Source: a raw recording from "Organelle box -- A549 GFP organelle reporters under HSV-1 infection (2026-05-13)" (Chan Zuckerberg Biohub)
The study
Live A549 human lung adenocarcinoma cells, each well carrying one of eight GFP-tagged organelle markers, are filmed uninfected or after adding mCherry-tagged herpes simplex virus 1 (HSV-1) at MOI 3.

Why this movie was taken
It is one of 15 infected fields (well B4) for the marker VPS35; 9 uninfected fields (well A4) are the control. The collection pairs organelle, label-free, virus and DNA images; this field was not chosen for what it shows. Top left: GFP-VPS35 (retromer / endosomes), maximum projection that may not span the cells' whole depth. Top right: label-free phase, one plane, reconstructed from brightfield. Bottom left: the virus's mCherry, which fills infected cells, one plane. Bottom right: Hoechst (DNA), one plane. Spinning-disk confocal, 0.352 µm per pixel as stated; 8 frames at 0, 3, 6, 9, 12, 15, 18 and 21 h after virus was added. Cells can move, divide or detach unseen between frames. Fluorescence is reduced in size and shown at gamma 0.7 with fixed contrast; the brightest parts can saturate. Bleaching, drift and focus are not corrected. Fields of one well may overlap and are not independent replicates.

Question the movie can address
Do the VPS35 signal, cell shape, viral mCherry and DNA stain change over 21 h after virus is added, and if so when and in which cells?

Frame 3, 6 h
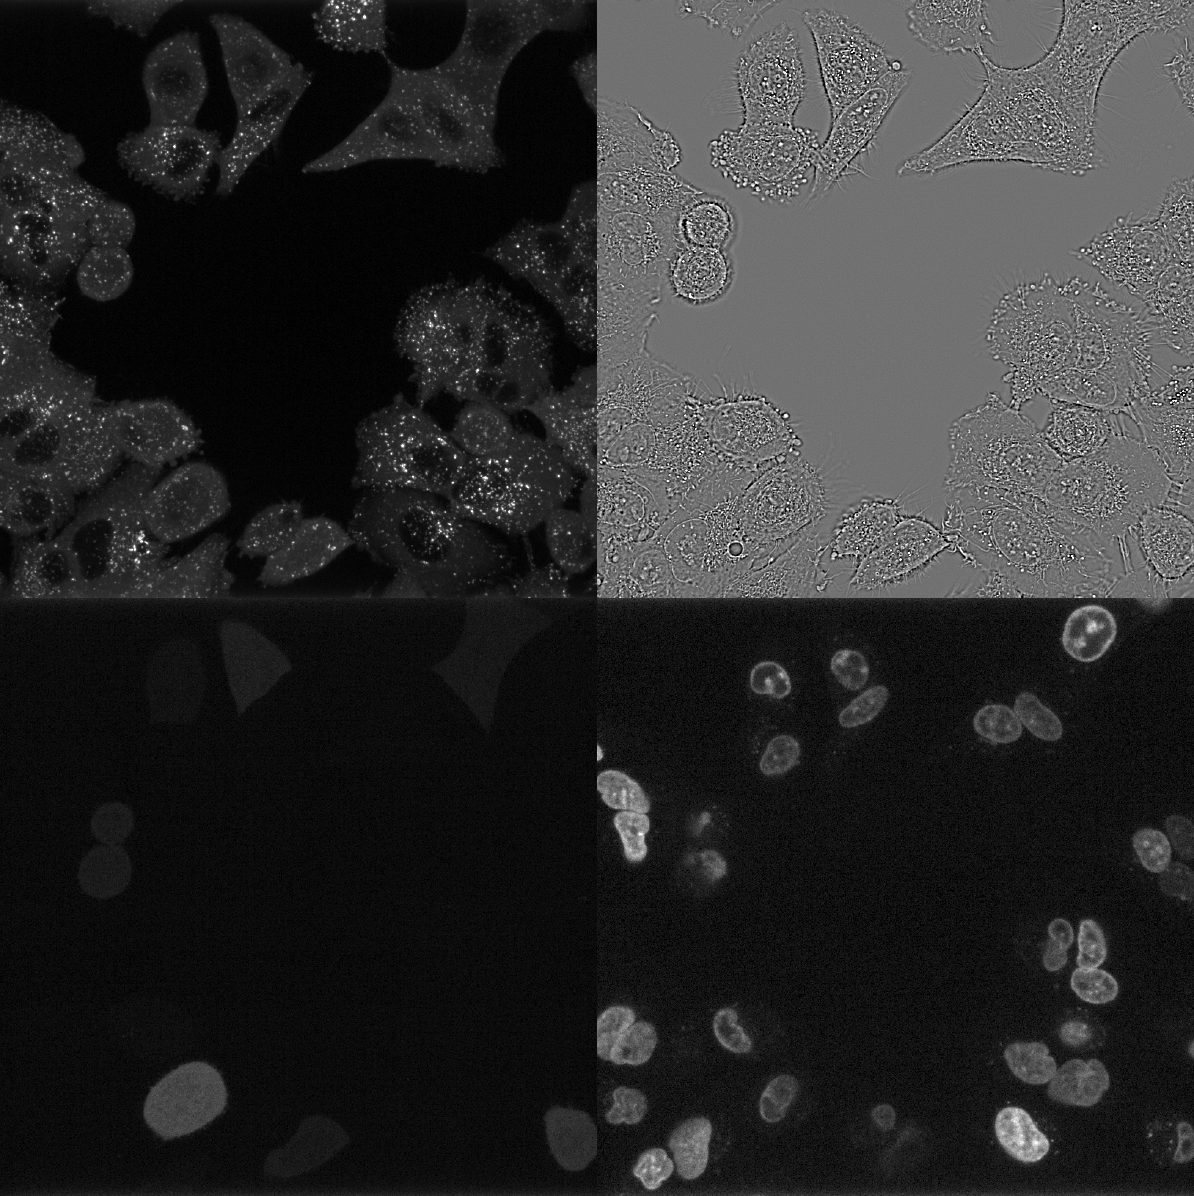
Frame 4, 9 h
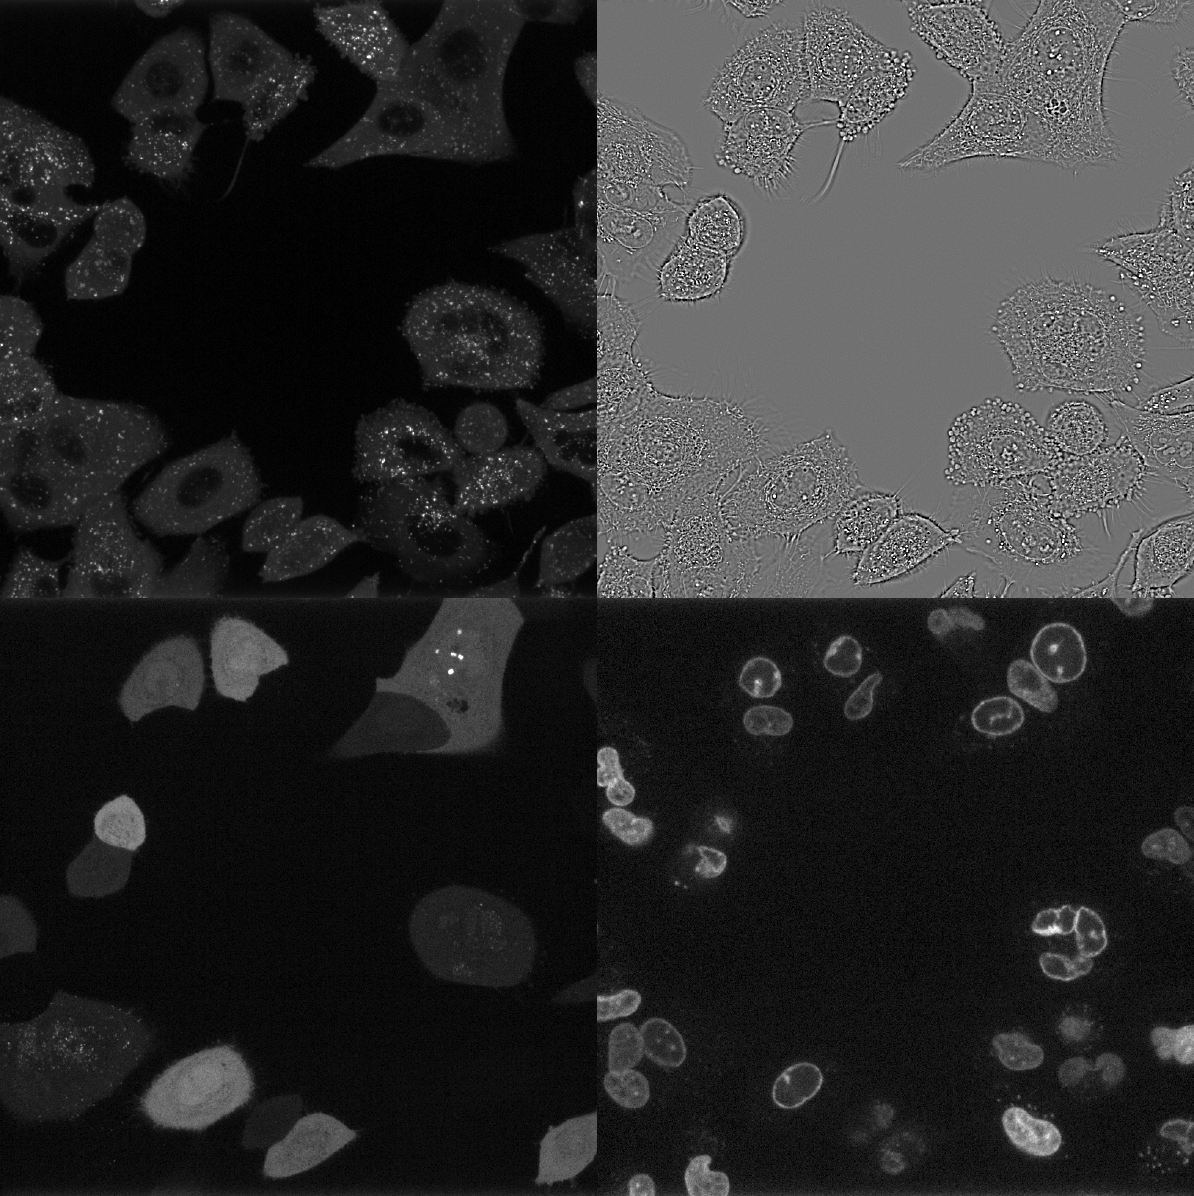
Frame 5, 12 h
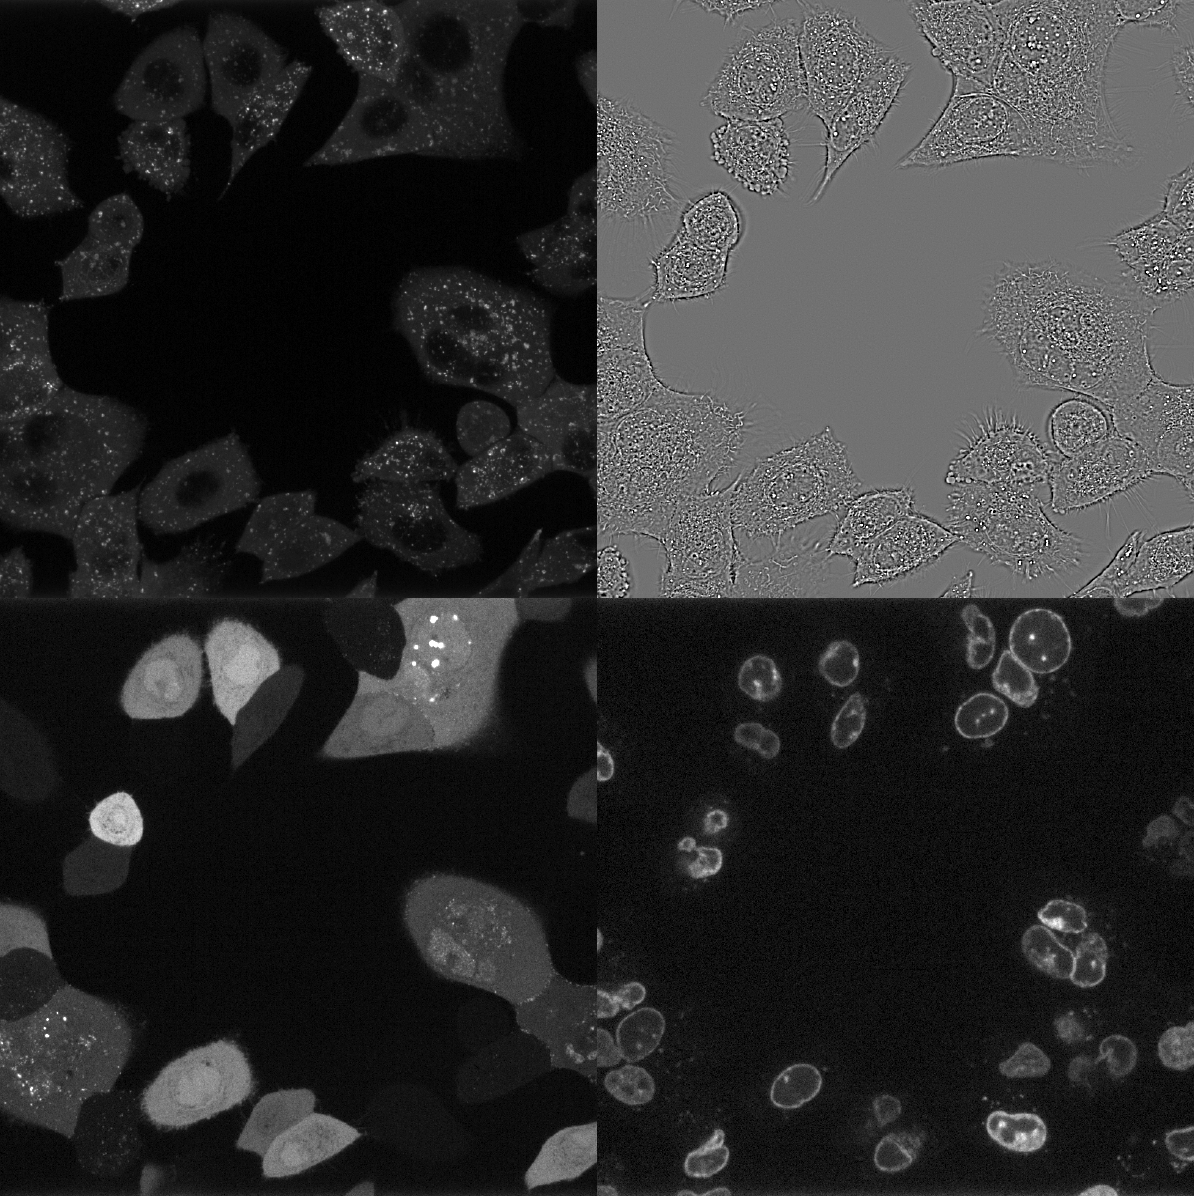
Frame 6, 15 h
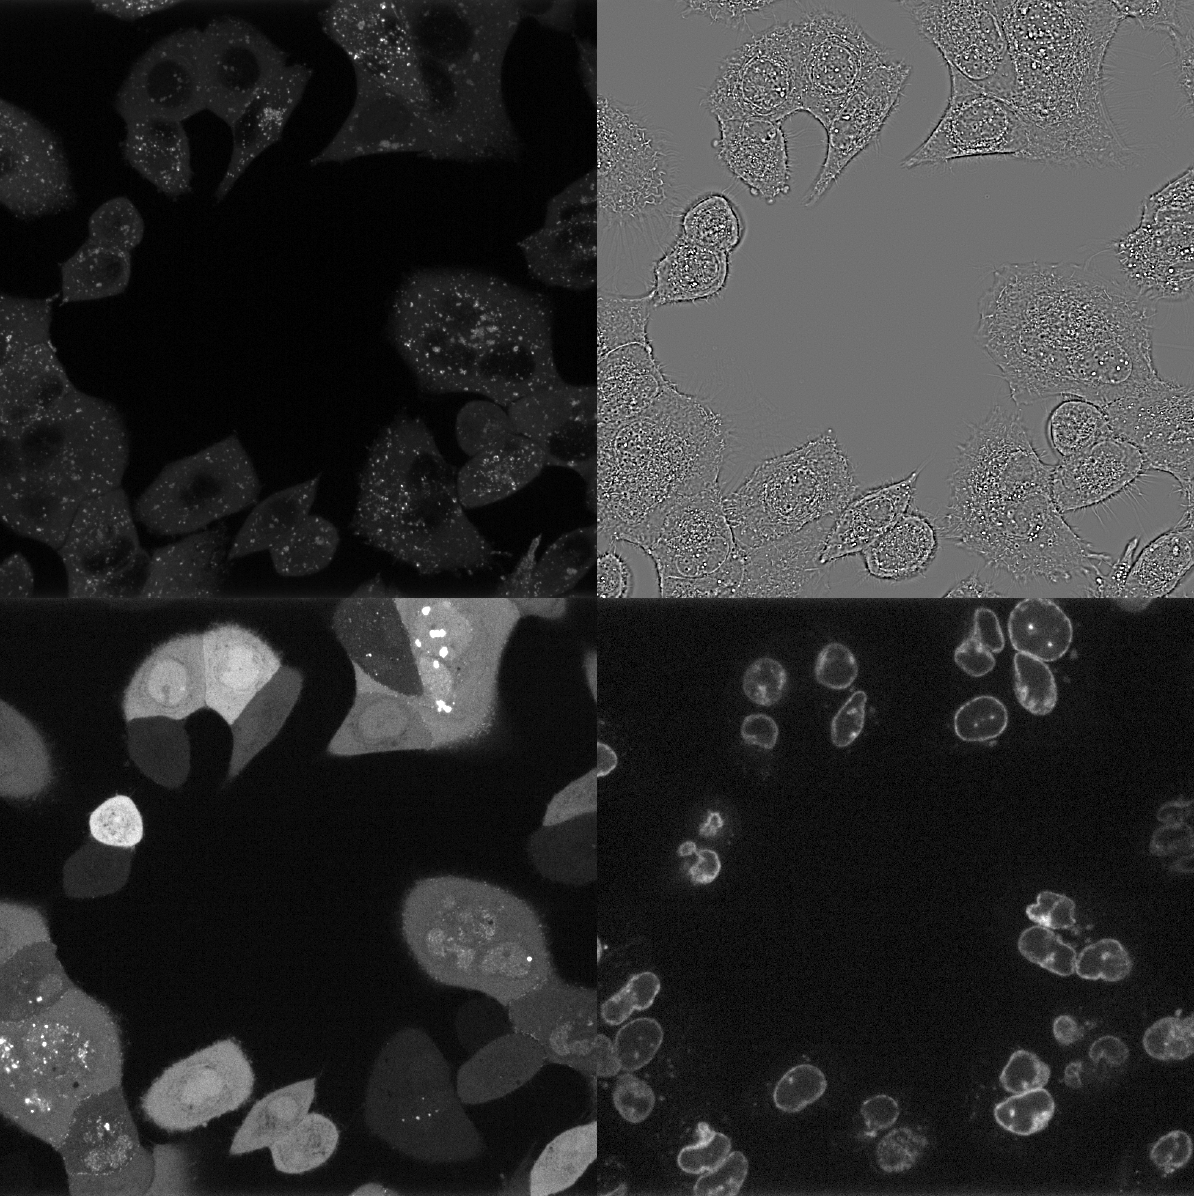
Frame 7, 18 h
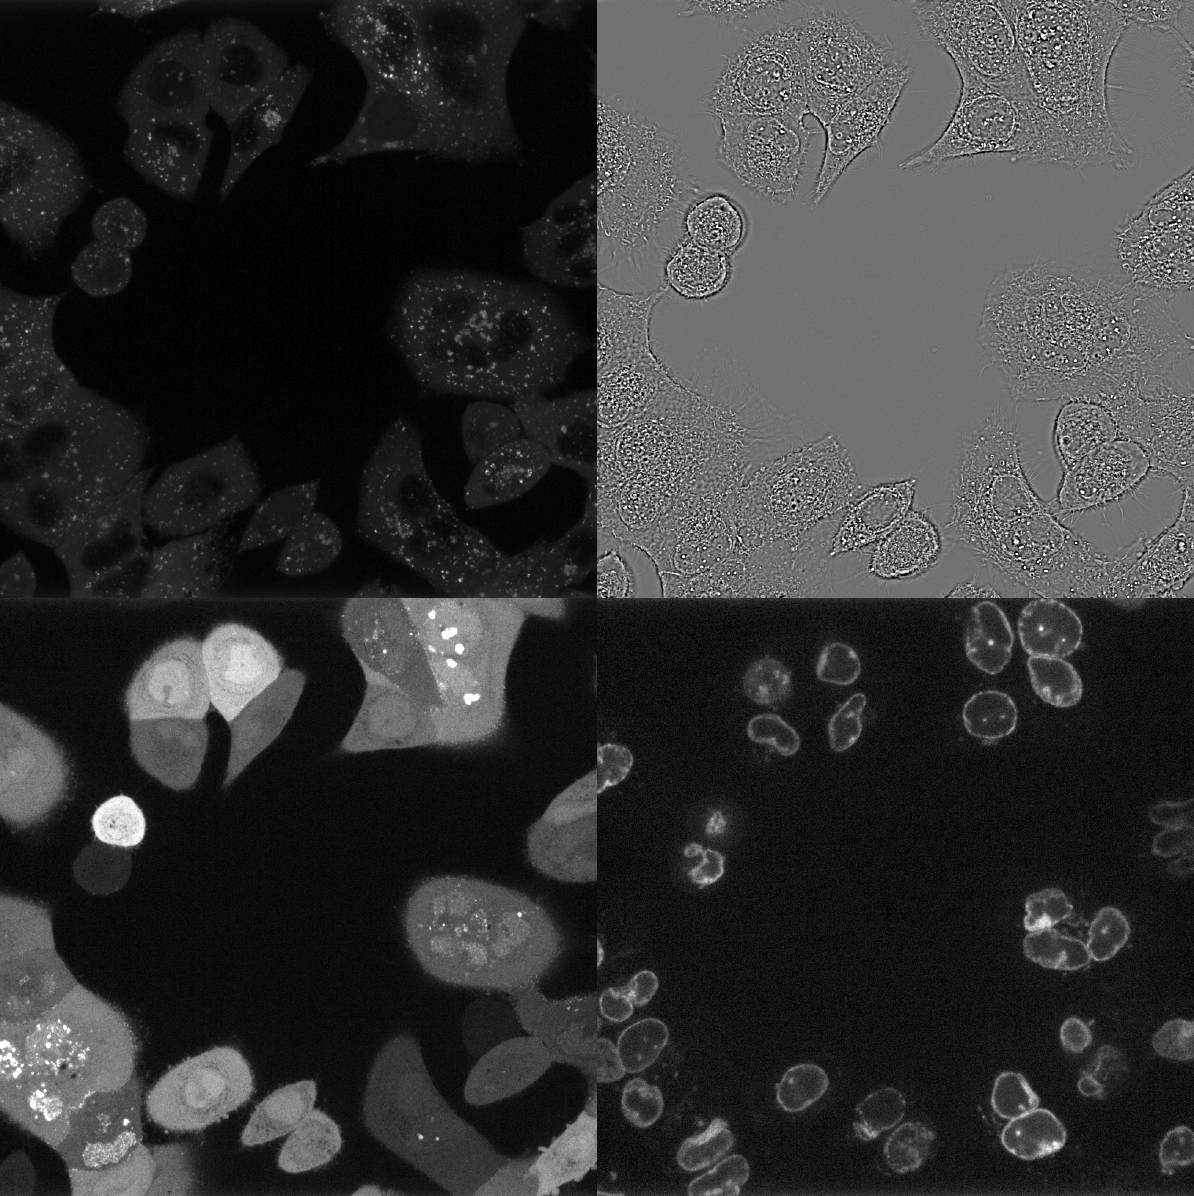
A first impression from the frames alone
Touching cells start with matched viral expression, then one soars and the other stalls. Seen: both cells round together by 3 h and have similarly weak mCherry at 6 h. By 9 h the upper one is much brighter, and it becomes the brightest cell in the close-up. The lower one stays dim to 21 h, while cells that switched on later overtake it, and its Hoechst is lobed from 12 h. The sharp step persists despite contact. Inference: the dim partner may have an abortive infection, through death, host shutoff or restriction, so early onset does not guarantee output. The upper cell's brightness may be partly raised by its compact shape.

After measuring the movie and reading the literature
Neighbouring infected cells start level, then diverge thirteenfold
Two touching lung cells began making a herpesvirus's red reporter at the same level at 6 hours, but one became about thirteen times brighter than its neighbour, which stopped gaining signal at 9 hours although it stayed intact.

What cannot be tested comes first: no death, membrane, viral-stage or 3D measurement exists here, so why the dim cell stalls is unknown.

Two neighbouring A549 cells are flat and angular when virus is added, and both are round and touching by 3 h. At 6 h their viral mCherry is the same: mean 0.0232 in the upper cell and 0.0236 in the lower. Three hours later the upper cell is over five times brighter, and it climbs to 0.82 by 21 h. The lower doubles to 0.058 at 9 h and then stays between 0.049 and 0.058. The observation therefore holds. In 1 of 24 hand-picked early cells, in four fields of one well, the reporter failed to rise from 9 to 21 h.

Could the imaging make this? mCherry is one plane, not a projection. Section areas differ by at most about 1.6-fold, the border is 1.1-1.4 µm wide, clipping is negligible, and moving the measuring disc leaves a ratio of roughly 11-18. Bleaching or gamma would affect both neighbours. A strict stop is less sure: the lower cell's one-plane total creeps up 14% to 15 h, then falls as it shrinks.

The dim cell did not visibly lyse: it keeps diffuse GFP and an intact outline, though its GFP falls rather more than its partner's (54% against 43%). Its nucleus is a hollow rim with a lobe and satellite body. At 21 h, 2 of 64 uninfected nuclei score as hollow, against 3 of 24 infected; at 9 h, 2 of 46 against 10 of 25. Marginalised chromatin accompanies HSV replication compartments, so I infer weakly that infection went beyond its earliest stage. Two measurements go against this: the nucleus already scored 2.33 at 0 h, and a first mask-based ratio showed no rim. Abortive infection is thus neither supported nor excluded.

Similar but later low plateaus occur in two of three other infected fields. Early level usually predicts output (Spearman 0.72 between 9 and 21 h), so this cell is an extreme. Uninfected fields have no signal.

The record has no paper. The nearest paper opened, PMC5676043, reports that in about 10% of HSV-1-infected H1299 lung cells reporter expression slows or stops, largely because of mitosis after onset. A failed mitosis is a real rival, given the rounding and lobed nucleus, though none was seen at 3 h spacing. Variable rates and rare abortive infections are also published, and ICP4 reporters normally reach steady state. What remains new is one example without visible division.

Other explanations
(1) Mitosis-linked arrest, about 12%. For: rounding by 3-6 h, partial re-spreading at 9 h, lobed nucleus with satellite body from 12 h; precedent in PMC5676043. Against: no condensed chromosomes or division seen; the partner rounded too and thrived. 3 h gaps could hide a failed mitosis. (2) Abortive infection by innate restriction, about 12%. For: low stable reporter. Against: hollow nucleus (weak), reporter doubled to 9 h. Untested. (3) Host shutoff or stress stopping synthesis, about 9%. For: GFP falls 54% from 6 to 21 h in the dim cell, rather more than 43% in the bright one. Against: the difference is small and bleaching is uncorrected. (4) Death or lysis, about 4%. For: late shrinking and rounding. Against: retained GFP and mCherry, intact outline to 21 h. (5) Focus or one-plane artefact, about 3%. Against: diffuse cytosolic signal, sharp edge, Hoechst rim in focus in the same cell. Bleaching or gamma would act on both neighbours and cannot make them diverge.

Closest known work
PMC5676043 (passages opened), nearest: HSV-1 reporter in H1299 lung cells, tracked 12 h; variable lag, slope and total; in about 10% of cells expression slows or stops, largely explained by mitosis after onset, with a mean slope near zero afterwards in 70% of dividing cells and initial slopes equal to non-dividers. Same: similar start, then a stop in some cells. Left as new: only this example, in A549 to 21 h, with no division seen, a bright contacting neighbour and a nuclear readout. PMC6570482 (passages opened): extreme variation in HSV-1 expression and in rate of progression; a rare abortive group with antiviral signalling, low or ICP4-negative, unlike this reporter-positive cell. PMC10901367 (passages opened): variable onset and progression to late reporter in neurons and Vero cells. PMC12153267 (passages opened): progeny appear only above a late-protein threshold. PMC7326776 (passages opened): ICP4-YFP reaches a steady state in single cells, so a plateau alone is not abortion. PMC6832731 (passages opened) and PMC5378911 (abstract only): chromatin marginalisation accompanies replication compartments. PMC5138200 (abstract only): few incoming genomes initiate expression per cell.

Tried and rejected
Automated rim/core ratio from Otsu masks went against the hollow-nucleus reading (lower nucleus 0.30-0.42 from 9 to 21 h against field means of 0.74-0.82); I set it aside because the values contradict the visible rim, probably because masks took in blur and halo around this nucleus. The radial score replaced it, applied equally to infected and control nuclei; it is permissive, with single control values up to 13.6. "Early level does not predict output" was rejected as a general rule: 9 h and 21 h levels correlate over 34 hand-picked cells (Spearman 0.72), and the dim cell is already low for its field at 9 h. The matching 6-to-21 h test was not run, as few cells are on at 6 h. The sample was hand-chosen, so no population frequency is claimed.

